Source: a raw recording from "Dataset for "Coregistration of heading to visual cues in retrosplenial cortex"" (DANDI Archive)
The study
Awake head-fixed mice sit under a two-photon microscope in a round, air-floated chamber with visual cues on its wall. Calcium activity is imaged in posterior dysgranular retrosplenial cortex to ask how this area relates the sense of heading to visual landmarks.

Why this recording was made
It is one of many, and was not chosen for what it shows. A motor turns wall and floor around female mouse SKKS090, with the first of two cue sets that were swapped between recordings. This is the first rotation block, listed as lit according to the protocol. Excitatory neurons express GCaMP6s (Slc17a7-Cre transgenic); brightening reports calcium rises from firing. One fluorescence panel, 1.63 µm per pixel (about 780 µm across), 150 frames over 0-59.6 s, about 0.4 s apart. Heading starts at 139° and increases through 0°; full turns end at 17.7, 34.6 and 52.1 s. Cue positions are not recorded. Each frame averages 4 raw frames, so fast events are blurred. Sideways motion was corrected by rigid shifts, but focus shifts remain; bleaching is uncorrected. Contrast is fixed; the picture may be rotated or mirrored. Timing assumes 10 frames/s, as in the paper (the file states about 20).
Question: which cells change brightness as the chamber turns, when, and does any change recur at the same heading on successive turns?

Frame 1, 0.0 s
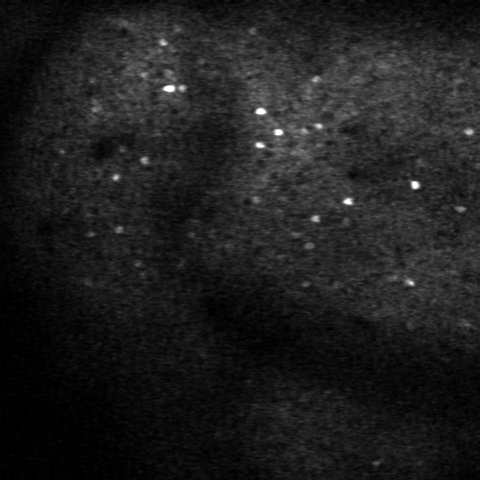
This is posterior dysgranular retrosplenial cortex, where excitatory neurons combine visual input with head-direction and spatial signals arriving, as known from other work, from visual cortex, anterior thalamus and the hippocampal formation. Spikes open voltage-gated calcium channels, and the calcium binds GCaMP6s, which brightens within a few hundred milliseconds and fades over a second or more, so a burst outlasts itself on screen. Because the head is fixed while wall and floor turn, the vestibular organs sense no rotation; heading must come mainly from the passing cues, with possible help from paw movements and eye position. A heading-tuned neuron should brighten at a similar heading on each turn, whereas arousal or movement need not follow that schedule.

At 139°, about a dozen scattered somata stand out strongly, including a loose group of three near the centre of the upper field and a bright cell beside a dimmer neighbour farther to one side. Most of the population blends into a faint haze of neuropil and out-of-focus cells, as expected if firing is sparse. Dark bands are probably shadows of surface vessels, where activity would be under-detected. One frame cannot separate recent firing from high resting indicator fluorescence, so tuning remains untested.

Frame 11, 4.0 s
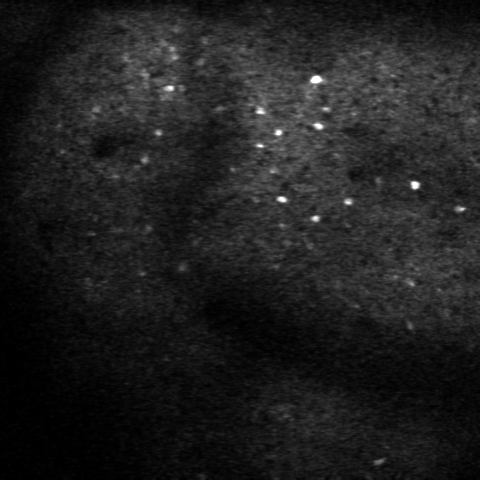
Different neurons now carry the activity: the active set is turning over one cell at a time as the chamber rotates to about 220°. A soma above and to the side of the central trio, faint at the start, brightens sharply between 2.0 and 2.8 s (roughly 180-195°) and is still bright at 4.0 s. A second soma, below the trio, emerges from 2.8 s and climbs, probably as a burst loads its cytosol with calcium. Meanwhile the brightest cell of the far-side pair and two of the trio dim over seconds, as expected when calcium is cleared after firing stops.

The tissue also makes a brief axial excursion at 0.8 s. For one step a cell nearer the lower vessel shadow flares while the mid-field soma and the dimmer partner of the far-side pair drop, and most of this reverses by 1.2 s. The two risers start later and climb over several steps, and the trio's third cell and a soma farther out stay bright meanwhile, so refocusing is a less likely cause of the rises.

This staggered order would suit heading tuning, but one pass cannot exclude movement or arousal. Heading-tuned risers should return near 20-22 s.

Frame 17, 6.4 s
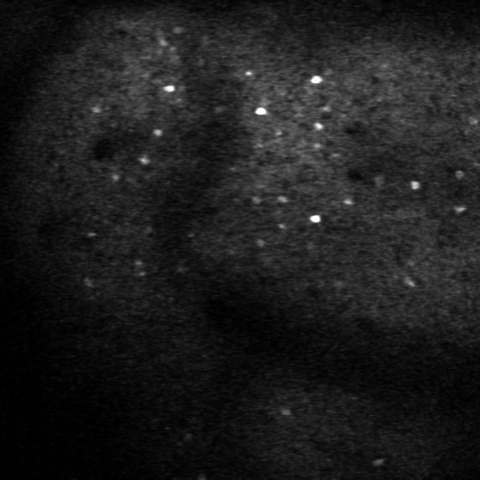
A second wave of recruitment arrives near 245° while part of the earlier active set falls silent. The uppermost trio neuron, still fading at 4.8 s, jumps at 5.2 s and stays intense, probably because a fresh burst reloads its cytosol with calcium. The lower of the two bright somata below the trio also climbs at 5.2 s and peaks by 5.6-6.0 s, as its neighbour dims. The trio's middle and lowest cells fade over about a second, consistent with calcium clearance after firing stops.

Several weaker somata emerge at 5.2-5.6 s, including some across the vessel shadow. Such near-synchrony could mean a shared landmark input, but arousal or a small focus shift could also contribute. The early riser above the trio remains bright across at least 75° of rotation, suggesting continued firing rather than one decaying burst. If the upper trio cell is heading-tuned, it should rise again near 22-23 s.

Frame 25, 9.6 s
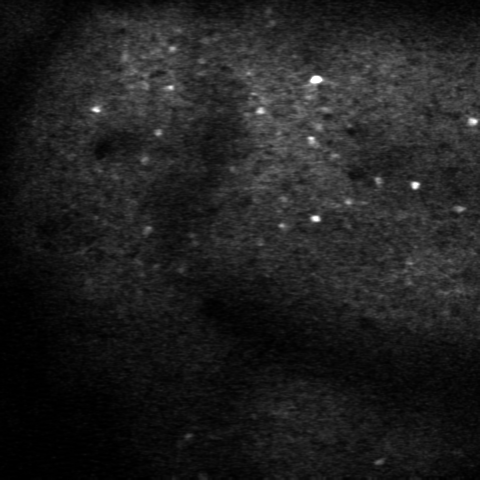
Activity keeps passing to new neurons, now at roughly 270-335°. Two somata near opposite margins of the upper field, one of them across the vessel shadow, are dim at first and brighten together from about 6.4 to 7.2 s (roughly 270-285°), staying bright to 9.6 s. Such distant partners could share a heading or landmark input, though arousal would also recruit them together. A soma in the central group emerges last: undetectable at 8.4 s, it appears by 8.8 s and peaks at 9.6 s (334°), probably as a short burst loads it with calcium.

Meanwhile, intense cells flanking the upper vessel shadow decline over two to three seconds, probably as calcium clears faster than sparse spikes reload it. The brightest upper-field neuron stays high, so it is either firing persistently, broadly tuned, or saturating the display.

Several weak somata disappear while the neuropil texture changes, so a slight axial shift may contribute. If tuned, the paired risers should return near 23.5-24.5 s and the late one near 26-27 s.

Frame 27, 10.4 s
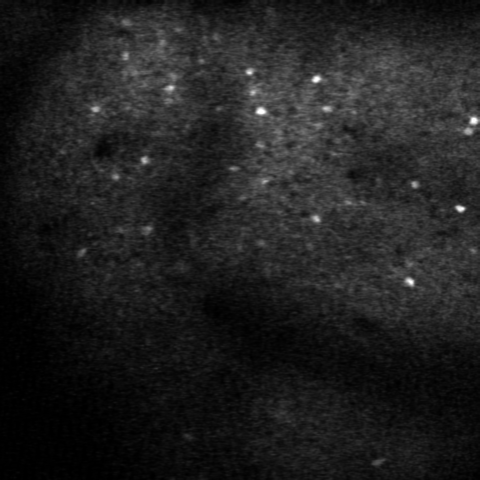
The tissue probably moves briefly through focus as the chamber passes roughly 335-350°, so most of this change is not firing. Between 10.0 and 10.4 s the mid-field soma, a bright far-side cell, the margin cell across the shadow and the late central riser all lose much of their brightness in one step. At the same time a soma above the large lower vessel shadow, one toward the far side and one at the far margin flare, as if a neighbouring optical section were entering view.

The flaring cells are the same ones that gained at 0.8 s, as judged by position, so the brain has probably returned to that displaced plane. The bright far-side cell and its flaring neighbour, about 80 µm apart, change in opposite directions because they sit at different depths, which says nothing about uniform arousal.

The paired margin cells seem to diverge, but the one that fades is on the side that lost focus, so their shared rise is neither supported nor refuted. The upper-field neuron looks smaller only in this displaced section. None of these flares should be treated as a heading-locked riser.

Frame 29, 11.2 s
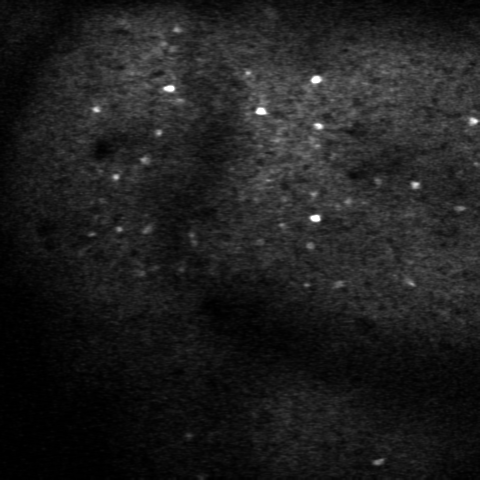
The tissue settles back toward its earlier plane as heading crosses 0° (about 350° to 7°), so many changes are recoveries. The mid-field cell below the central group regains its former intensity by 10.8 s, and a far-side cell that had dimmed partly recovers. Its neighbour, about 80 µm away, nearly disappears, and the soma above the large lower vessel shadow fades sharply, both having flared only while the section was displaced.

Two somata end up brighter than before the excursion, so fresh firing is likely in them. One beside the upper vessel shadow had sunk to about half its brightness by 9.6-10.0 s and is intense at 10.8-11.2 s. Another, in the upper field, was dim from 8.8 s, is distinct at 10.8 s and bright at 11.2 s. Probably continuing spikes load calcium faster than it is cleared.

The late central riser reappears at 10.8 s at about half its 9.6 s height and then fades, which fits one burst interrupted by the shift. If heading-tuned, the two risers should return near 27.5-28.5 s.

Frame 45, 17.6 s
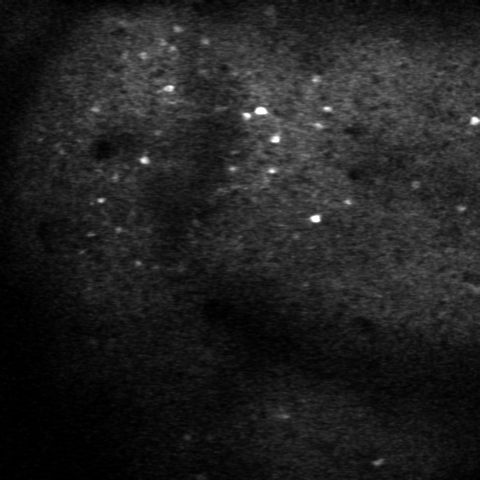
Firing shifts into a compact central patch and holds there as heading moves from about 7° to 139°. Two somata, one about 25 µm from an already bright neuron, emerge by 12.4 s (32°) and strengthen. Two weaker ones below them are distinct by 13.2 s (48°). All four are still visible at 17.6 s, so repeated spiking probably keeps reloading calcium, as single bursts should decay within a few seconds.

The rest of the population follows different schedules. Weak somata across the vessel shadow fade by 12.4 s, and an intense upper-field neuron collapses between 15.6 and 17.6 s. Another across the shadow strengthens. These opposing changes argue against uniform arousal. A soma near the collapsing one jumps only at 17.6 s; it had also brightened in the displaced plane at 10.4 s, so it may mark another axial movement.

Although the heading nearly matches the start, this cluster is not the opening trio: only the uppermost trio cell belongs to both, the lowest is dark, and the new middle soma lies about 12 µm from the old one. The four central risers should return near 28.5-30.5 s.

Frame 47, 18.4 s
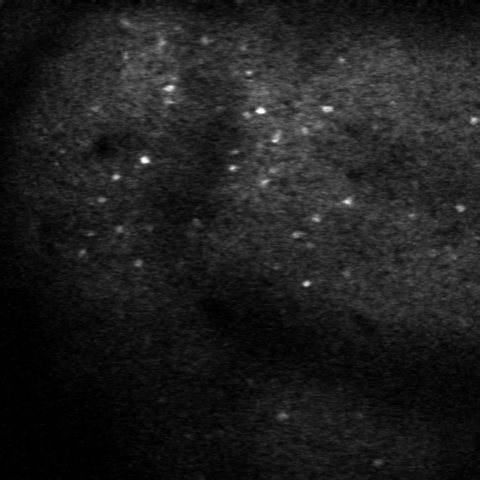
The second turn opens (about 139° to 158°) with many neurons changing at once, and tissue moving through focus probably explains much of it. The brightest soma below the central cluster falls from intense to faint within 0.8 s. One central neuron changes from a rounded body to a thin slant, another fades as a different soma appears about 20 µm away, and weak cells swap across the field, as if a new optical section were entering view. The pattern of gains and losses resembles the excursions at 0.8 and 10.4 s, so the brain may be moving to one repeated position.

Some firing may have changed too. A soma above the large lower vessel shadow appears by 18.0 s and is bright by 18.4 s; it lies about 170 µm from the cell that flared above that shadow at 10.4 s, so it is a different neuron. Another, about 60 µm from the fading cell, strengthens steadily. The upper-field neuron that began to collapse earlier continues down to near background, a decline too long to be this shift alone. The uppermost trio neuron and one across the upper shadow stay bright.

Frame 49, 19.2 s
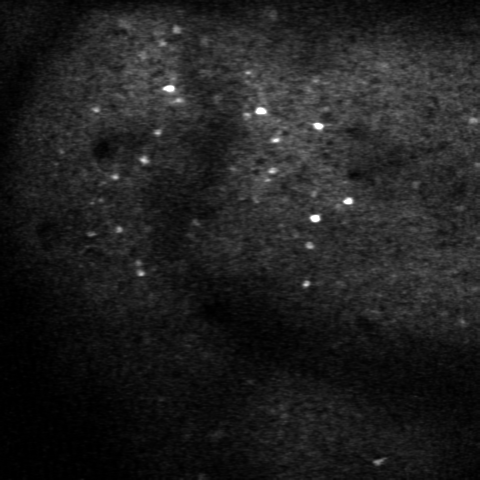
The tissue has probably moved back toward its earlier focal plane between about 158° and 176°, undoing several of the last changes. The slanted central neuron is compact again. About 20 µm apart, the soma that had just appeared fades as its neighbour re-emerges, and the mid-field cell that had plunged climbs from faint to its former intensity by 18.8 s. Such paired reversals within a second or two are easier to explain by cells leaving and re-entering the optical section than by neurons stopping and restarting in concert.

Two somata behave differently and are better candidates for real firing, because they stay bright or gain through both the excursion and the return: the mid-field cell about 60 µm from the returning one, now intense, and the soma above the lower vessel shadow, which peaks at 18.8 s and dims only slightly by 19.2 s. Fresh bursts have probably loaded both with calcium.

Another soma, beside the central group, brightens abruptly at 18.8-19.2 s as a neighbour about 30 µm away vanishes, so its rise may be partly refocusing. The far-margin cell recruited on the first turn keeps dimming instead of recovering, compatible with its firing having slackened.

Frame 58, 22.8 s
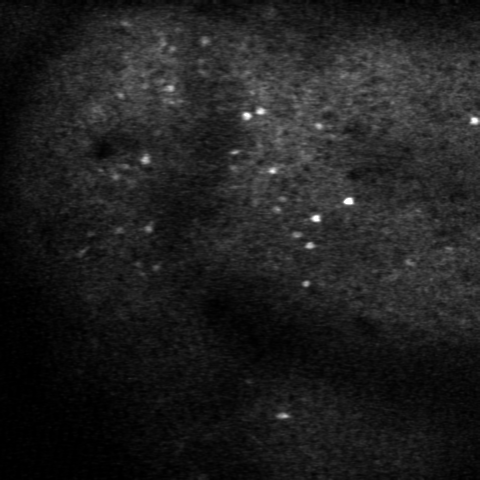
Firing shifts between neurons again as heading moves from about 176° to 253°, with small focus changes superimposed. The far-margin cell that rose near 270-285° on the first turn had faded and now strengthens from 20.4 s, bright by 21.6 s (202-228°). The soma about 25 µm from the uppermost trio cell, recruited near 32° on the first turn, rises again between 21.6 and 22.4 s (228-245°). Both hold to 22.8 s, so new bursts are likely, but each fires at a heading well away from its first one.

The uppermost trio neuron and the bright cell across the upper vessel shadow instead dim over seconds, compatible with calcium clearance as spiking slackens.

One of the central risers first distinct at 48° climbs by 20.4 s, then dims at 21.6 s, recovers at 22.4 s and dims again. A lower-field soma brightens and dims in the opposite order, suggesting slight axial movement back and forth.

The predicted returns have not occurred. The first turn's early riser stays near background through 20-22 s, its second riser shows only a weak bump, and the uppermost trio cell falls when it should have risen near 22-23 s.

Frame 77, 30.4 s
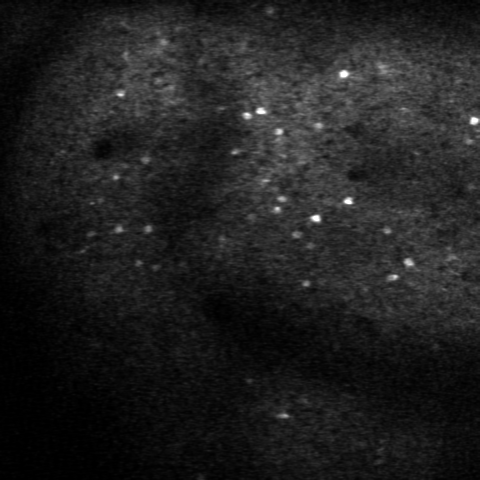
Firing is handed to a new set of neurons as heading moves from about 253° through 0° to 53°. An upper-field soma, faint at 25.2 s, appears by 26.4 s (304-330°) and is brightest from 29.6 s, so repeated bursts probably keep loading its calcium. A soma across the vessel shadow also brightens by 26.4 s but fluctuates. On the far side, one soma climbs gradually and a close neighbour becomes distinct by 30.4 s.

Two central-group somata fade over several seconds, a pace compatible with calcium clearance as spiking slackens. Two bright cells beside them persist through more than 160° of rotation, which suggests untuned firing or high resting fluorescence.

The first-turn predictions fail here. Of the paired margin risers, one stays near background through 23.5-24.5 s and the other had been bright since 21.6 s. The brief late central riser of 334° does not reappear as heading passes 300-360°. Of the four central risers, three are dark at 28.5-30.5 s and the fourth, bright since 22.4 s, is fading. The upper-field soma and its companion across the shadow are different neurons from the paired risers.

Several weak cells also swap around 26.4 s, so focus may contribute.

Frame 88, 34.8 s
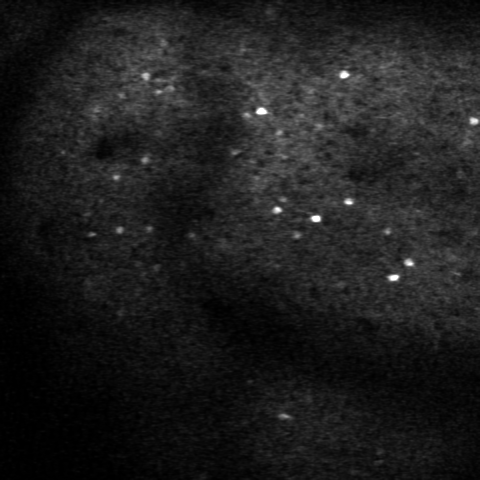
Heading moves from about 53° to 144°, completing the second turn, and firing strengthens in one far-side neuron as several central ones quieten. The lower cell of a far-side pair brightens from 30.8 to 32.0 s (61-86°) and stays intense through 33.2 s, while its partner, about 35 µm away, dims and then recovers; a fresh burst in the lower cell is likely. Two somata in the upper central group fade over seconds, consistent with calcium clearance, while their bright neighbour persists. The upper-field riser has now stayed bright through about 180° of rotation, too long for narrow heading tuning.

Twice the tissue probably slips briefly out of focus. At 31.6 s (78°) the mid-field soma loses about half its brightness for one step while a far-margin cell and others flash. At 34.0 s (127°) many somata dim as others appear near the far margin, and most of this reverses by 34.8 s. A soma across the vessel shadow appears only at 34.8 s, with weaker neighbours, and may be partly refocusing.

The heading is back near 139°, but the opening pattern is not: the opening pair across the upper shadow is weak, and the trio's lowest cell is dark. The far-side pair lies elsewhere.

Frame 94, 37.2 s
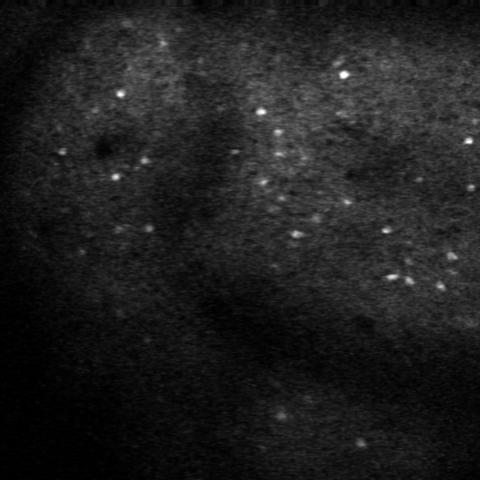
The imaged plane probably shifts axially again as the third turn opens (about 144° to 193°), masking much of the firing. Little changes until 36.4 s (177°), except that the soma below the trio, the first turn's second riser, begins to strengthen. By 36.8 s, the brightest central neuron, its neighbours and both far-side cells dim, while several weak somata appear farther out and below the vessel shadow. One far-side cell is nearly lost as another emerges about 30 µm away, and a dark vessel profile tightens; calcium clearance alone would not explain such coordinated swapping.

Two somata begin rising slightly earlier, one across the upper vessel shadow and one at the far margin. Both also flashed at 31.6 s, when the tissue was displaced, and the margin cell's neighbour fades now, so they probably mark the approach of that plane more than fresh firing.

The first turn's early riser stays near background across its 180-195° window, and the somata that emerge above the central group lie elsewhere. That neuron has now failed to repeat on two turns. The upper-field neuron bright since 26.4 s remains so, further weakening narrow heading tuning.

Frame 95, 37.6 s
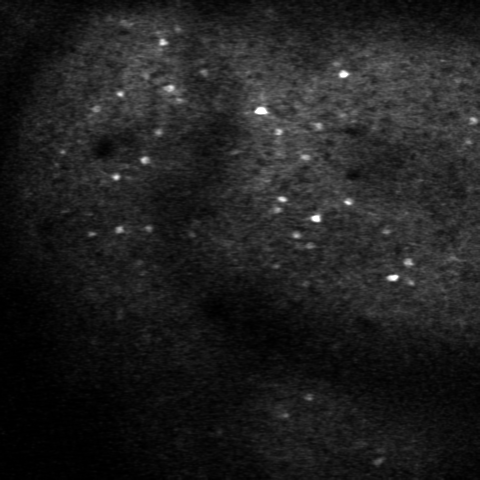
The tissue has probably moved axially again, this time back toward the plane held before 36.8 s, so most of this 0.4 s step (about 193° to 202°) reflects cells crossing the optical section. A diffuse soma in the central group becomes compact and intense, with two others nearby strengthening, while two different central somata and several on the far side disappear. GCaMP6s cannot clear calcium that quickly in so many neurons at once, and weak somata also appear across the upper vessel shadow.

The far-margin soma collapses from intense to faint as its neighbour, about 35 µm away, strengthens, reversing their earlier exchange, so its brightness follows focus.

The trio's uppermost cell, bright since the start, widens again with the return. One strengthening soma is the first turn's second riser, which had already begun to gain before the shift and now lies within its earlier window of roughly 190-220°. It also brightened at other headings on the second turn, and refocusing contributes here, so this is at most a weak hint of recurrence.

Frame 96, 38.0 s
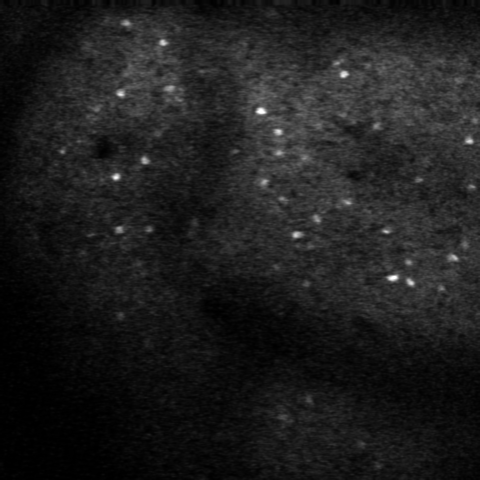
The brain has probably shifted axially yet again, back toward the 36.8 s plane, so this 0.4 s step (about 200° to 209°) says little about firing. In the central group, the compact soma that had just become intense falls to a weak body and two neighbours fade or vanish, while two other somata emerge above them and one below strengthens. The far-margin pair trades places a second time. GCaMP6s decays too slowly for such losses after strong bursts, and reversals this quick suggest tissue moving back and forth, perhaps as the mouse braces or steps, though behaviour is not shown.

The bright soma above the central group dims slightly as it holds its position, so its intensification at 37.6 s was probably at least partly refocusing. One far-side neuron stays intense while a close neighbour brightens, but other somata nearby appear or fade, so fresh firing cannot be separated from focus, and no recurrence is shown.

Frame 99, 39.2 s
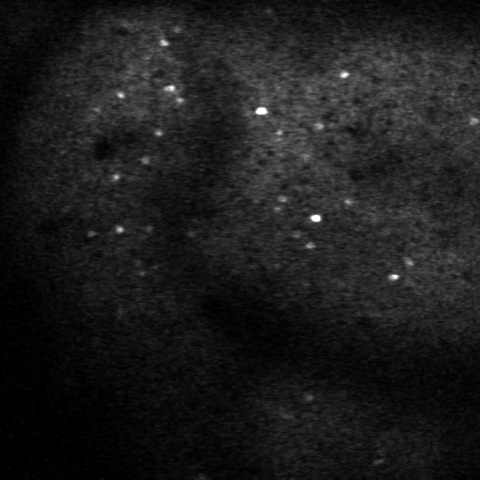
The tissue has probably returned to the plane held at 37.6 s and then settled, so most of the change between about 210° and 235° is a single refocusing step. By 38.4 s the compact central soma is intense again while a nearby one fades, and several far-side somata disappear together. A soma beside the upper vessel shadow strengthens as another farther up is nearly lost. Most of these neurons then change only modestly to 39.2 s, without the spread-out rises and decays expected from a wave of GCaMP6s transients.

The central soma's repeated rapid reversals suggest sustained calcium in a cell crossing the optical section. The bright soma above the central group, the trio's uppermost cell, also widens at 37.6 s, shrinks at 38.0 s and recovers, so focus shapes its apparent changes while its calcium stays high. Because it was already bright at every earlier heading, its brightness through 235° says nothing about recurrence.

During the steadier 0.8 s, the far-margin neuron that had been bright before the shifts gradually becomes distinct again, which may be continued firing returning to view.

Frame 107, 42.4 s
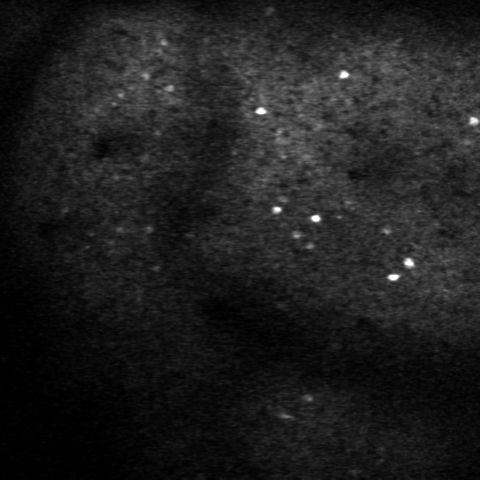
Firing now gains in a few neurons on one side of the upper vessel shadow and ebbs in many across it, as heading moves from about 235° to 302°. The risers climb without the earlier back-and-forth reversals. One central soma, weak through 40.0 s, is clearly brighter by 40.4 s (259°) and holds. A far-margin cell strengthens over the same steps, and the upper member of the far-side pair builds until it is intense at 42.4 s. Repeated bursts are probably loading calcium in each. The pair's lower cell stays bright, as it was near 139°, which argues against narrow heading tuning.

Across the shadow, several somata fade over one to three seconds, a pace compatible with calcium clearance, although slow tilting of the optical section could produce this one-sided loss.

Position matching gives no recurrence here. The central riser was dark throughout the first turn, and it was already strong at 35-36 s, before the focus shifts, so part of its rise may be recovery. The far-margin cell has now brightened at about 270-285° on the first turn, 202-228° on the second and 235-260° on this one, and it too was bright before the shifts. Its partner across the shadow, recruited with it on the first turn, stays dim.

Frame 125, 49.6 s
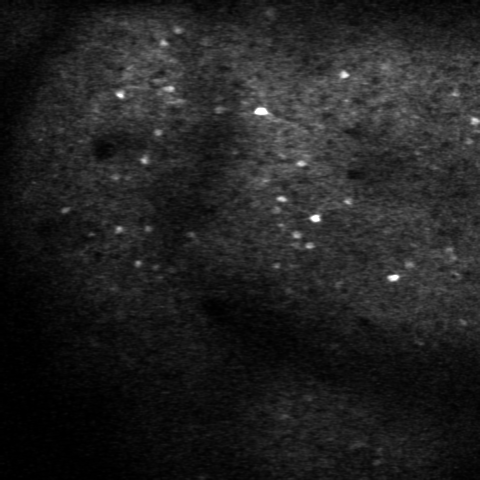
A brief burst in one central neuron gives the nearest thing yet to recurrence, as heading moves from about 302° through 0° to 90°. The soma that fired late on the first turn, peaking at 334°, brightens again at 44.0 s (334°), peaks at 44.8-45.2 s (351-0°) and fades over about two seconds, as calcium clears. It stayed dark at these headings on the second turn, so two passes out of three match, with peaks some 20° apart.

A far-side neuron falls silent: the pair's upper cell is intense until about 45.2 s, then fades stepwise, a pace compatible with GCaMP6s clearance. Its lower partner persists, which argues against a shared loss of focus. A different central soma, dark until 48.0 s, fires a short burst peaking near 49.2 s (82°).

The trio's uppermost cell, beside the shadow, dips at 44.4-44.8 s and then intensifies. A thin line extending from it by 49.6 s is probably a dendrite, revealed by high calcium or a shift into plane. Across the shadow, many somata become distinct from 46.0 s, and a central pair about 20 µm apart trades prominence by 49.6 s, so axial movement probably contributes.

The four central risers of the first turn stay dark or very weak near 32-48°.

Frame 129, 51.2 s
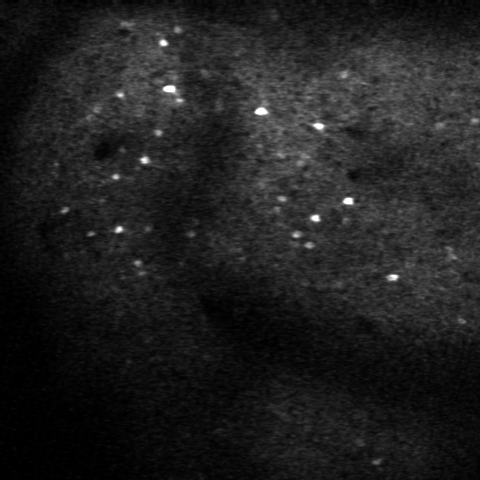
Many neurons brighten almost together as heading moves from about 90° to 123°, so shared drive or a lasting focus change is as likely as a sequence of heading-tuned bursts. Across the upper vessel shadow at least six somata gain within one step at 50.0 s (98°), several having begun at 49.2-49.6 s, and the brightest holds. On the near side, a soma about 100 µm from the persistently bright cell beside the shadow is first distinct at 50.4 s (107°) and intense by 50.8 s, while one beside the central group climbs over the same steps. Both hold to 51.2 s, so bursts are probably loading calcium faster than it clears. An upper-field soma and a far-margin one fade stepwise, compatible with clearance.

The faint tissue texture also changes from about 50 s and has not reverted by 51.2 s, and the presumed dendrite disappears while its soma stays intense. An axial shift that persists therefore probably contributes, unlike the brief excursions before.

The first turn also brought a new upper-field soma and a collapse near 110-140°, but those were different neurons: the new soma then lay about 30 µm away, and the collapsing cell was another. This is not recurrence.

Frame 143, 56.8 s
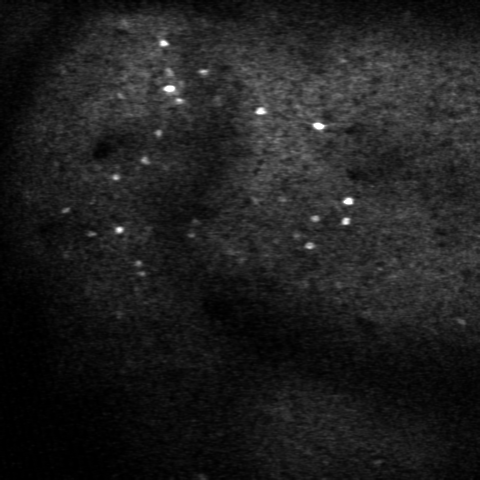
As the fourth turn begins, several central neurons quieten while one neighbour starts firing late, over headings of about 123° to 245°. A far-side soma, intense at 51.2 s, is weak by 53.2 s (165°) and lost by 56.8 s. Two central-group cells and one across the upper vessel shadow fade more gradually. Most bright somata hold steady and no neighbours swap in concert, so calcium clearance after spiking slackens is likelier than a focus shift.

A soma about 30 µm from a persistently bright cell shows a small rise at 52.0-53.2 s (140-165°), sinks again, then becomes intense between 56.4 and 56.8 s (237-245°), suggesting a fresh, stronger burst. Another central soma brightens by 53.6 s (174°) and holds.

The late rise is not a return: this soma was dark as heading passed 220-260° on all three earlier turns. No comparably sharp rise appears at 180-195°, and the first turn's early riser stays at background. The near-side soma recruited around 107° remains intense past 230°, which argues against narrow heading tuning.

